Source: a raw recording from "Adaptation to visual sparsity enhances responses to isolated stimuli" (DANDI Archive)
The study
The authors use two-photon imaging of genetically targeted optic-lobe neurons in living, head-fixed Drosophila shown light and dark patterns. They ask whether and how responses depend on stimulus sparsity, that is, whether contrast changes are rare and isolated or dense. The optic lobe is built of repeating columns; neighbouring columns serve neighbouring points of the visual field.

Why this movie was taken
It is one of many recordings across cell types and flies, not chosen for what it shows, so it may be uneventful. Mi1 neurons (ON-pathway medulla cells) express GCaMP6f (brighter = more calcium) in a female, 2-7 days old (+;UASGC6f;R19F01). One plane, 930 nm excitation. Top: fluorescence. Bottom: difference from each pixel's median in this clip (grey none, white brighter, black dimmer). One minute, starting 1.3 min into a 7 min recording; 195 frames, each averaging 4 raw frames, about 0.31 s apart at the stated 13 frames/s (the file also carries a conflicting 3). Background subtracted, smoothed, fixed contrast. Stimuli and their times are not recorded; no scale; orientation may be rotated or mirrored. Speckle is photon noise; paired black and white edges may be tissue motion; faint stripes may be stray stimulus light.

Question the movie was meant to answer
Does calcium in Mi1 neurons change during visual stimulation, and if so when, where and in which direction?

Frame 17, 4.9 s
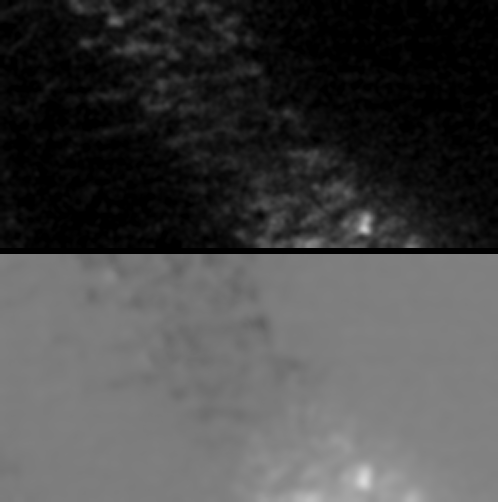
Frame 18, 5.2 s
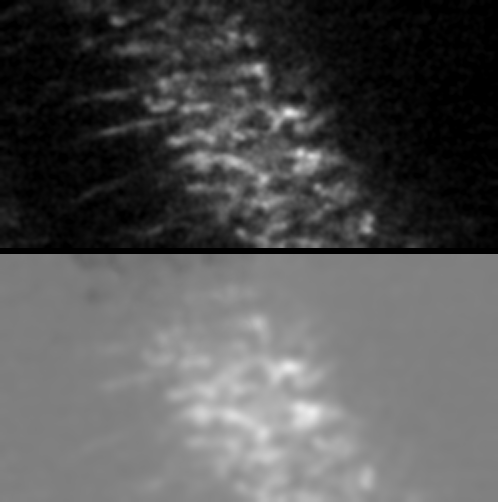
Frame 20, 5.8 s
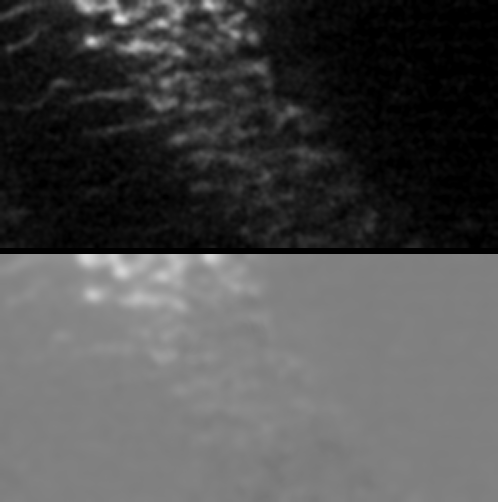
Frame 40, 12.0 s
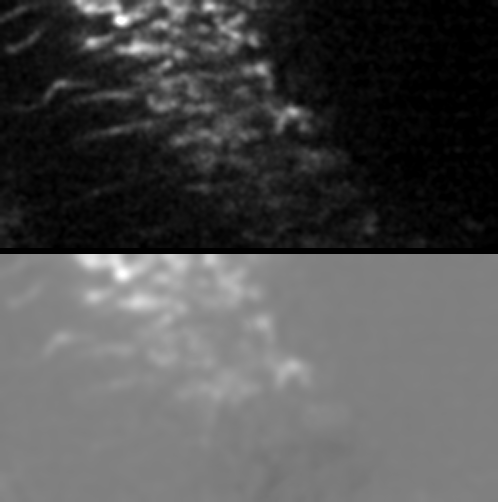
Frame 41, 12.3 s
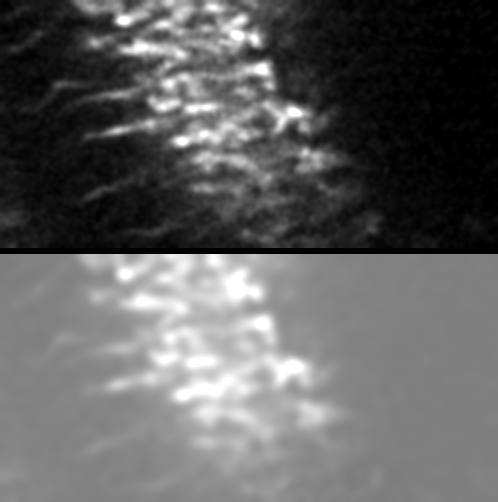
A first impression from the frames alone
Isolated waves raise Mi1 calcium far more than the individual peaks of the long patchy period. The same arbors reach roughly 5-7 times rest in excess calcium when activity is isolated by seconds of rest. In the patchy period, where zones switch on and off every second or so, the median peak is only about 1.8 times rest (values from the notes). This is the contrast the study asks about. One guess is that dense contrast recruits feedback or normalising inhibition that trims each ON response. Smaller, weaker or briefer bright features would give the same result, and the last seconds are both dense and high, so density alone cannot be the full explanation.

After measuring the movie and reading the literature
Lone sweeps beat patchy flicker in fly neurons
In one fly, light-sensing Mi1 neurons brightened about 2.3 to 3.4 times more during three sweeps crossing the whole view than at a typical peak of a long spell of scattered local activity, but the two periods look like different stimuli, so the film cannot say whether crowding weakened the response.

Which stimulus the fly saw is not recorded, so the test this finding needs, the same local light step with only its surroundings changed, cannot be run. What follows is a confirmed difference with an untested cause.

Mi1 cells are columnar ON-pathway neurons of the fly medulla. In this one fly their arbors rest dark for seconds, light up together in brief waves, then enter a 31 s spell in which local groups switch on and off, and end in strong, dense activity.

The difference is real. In 8 of 8 zones the weakest of three complete waves exceeds the typical patchy peak; 23 of 24 zone-waves exceed the largest patchy peak of their zone, and 1 of 171 patchy peaks reaches its zone's weakest wave. The ratio is 2.3 to 3.4 by zone, and 2.7 to 2.9 whether single pixels or large areas are measured, so pooling did not dilute the patches. Peaks are equally wide in time, so frame averaging is not the cause; saturation, motion and bleaching are too small. The split is not absolute: 58% of single pixels reach their weakest wave peak at least once in the patchy spell.

The cause is open. All three complete waves travel across the band in about half a second, alternating direction, whereas patchy activity sits in fixed blocks. That suggests wide moving edges against stationary flicker, so size, motion and contrast may all have changed with density. Similar flashes and sweeps in an Mi1 and an L5 film suggest a stock probe, although some large events in other films do not travel along the band.

Slow adaptation is unlikely: 0 of 12 first patchy peaks reach 4, and later ones are no smaller. Fast suppression by neighbours is less clear. Peak size did not fall when distant zones were active, and simulated strong suppression would have been found in 98% of runs, but mild suppression in only 57%. Suppression pooled beyond this field would be missed. Peaks in the dense last seconds have a median of 5.4, so density alone does not cap Mi1, but their stimulus may be stronger.

The nearest paper opened, PMC10256145, shows that a moving surround cuts Mi1 peaks to 67% with a matched centre. The fall here, to about 36%, is larger, hinting that weaker local drive contributes. The source record's title already states that sparsity adaptation enhances responses to isolated stimuli; its full text was not found. In another Mi1 film, patchy activity nearly equalled one sweep (6.85 against 7.31) but not others. Nothing is established as new.

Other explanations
1. Fast spatial normalisation by surrounding contrast: 0.3 as main cause. For: known in Mi1, moving surround leaves 67% of the peak (PMC10256145); C2 silencing raises Mi1 peaks (PMC13211874). Against: the fall here, to about 36%, is larger; and peak size does not drop when far zones are active (n=148, rho 0.12, shift null -0.25 to 0.27). Positive control: injected suppression with gain varying 0.33-0.63 is detected in 98% of runs, but a mild one (0.66-0.87) in only 57%. So strong, varying suppression from within this field is unlikely; mild suppression, or suppression pooled beyond the field, is not excluded.
2. Slow adaptation to dense statistics: 0.07. Against: small first peaks, no decline, no link to own recent activity (rho 0.07, p=0.40; this last test had no positive control).
3. Measurement artefact: 0.03. Averaging 4 raw frames could blunt peaks, but widths are equal; smoothing and pooling do not change the ratio; at most 0.75% of top-panel pixels saturate, which would shrink, not create, the difference; 26 frames read shifts above 1 px (maximum 2.4), too few and small; late recovery excludes bleaching; dark-field spill follows tissue signal (9 rest, 29 waves, 13 patchy, 26 end).

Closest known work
Nearest paper opened: PMC10256145 (passages). Same: Mi1 with GCaMP6f, lower peaks when the surround is dynamic (67% in Mi1, 24% in Tm3). Differs: the centre step is matched there; here it is unknown. It cites Drews et al. 2020 (not opened) for fast, spatially wide, feedback-derived normalisation.
PMC13211874 (passages): C2 GABAergic feedback lowers and sharpens Mi1 ON responses to full-field flashes; sparsity not compared in the passages read.
PMC11450186 (passages): luminance gain control by spatial pooling in Tm1/Tm9; other cells, other signal.
Source study: record abstract only, no PMC id found.
Left as new: nothing established; only an uncontrolled amplitude ratio in one fly.

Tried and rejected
Spatial dilution; frame averaging by peak width; motion, saturation, bleaching; stray light. Slow adaptation by epoch and own history: no effect. In-field surround suppression: no effect, with a positive control showing it would miss mild suppression. Cross-movie comparison: no matched case. My earlier wave-travel range (1.0-1.7 frames) included the truncated wave; for complete waves it is 1.4-1.8.

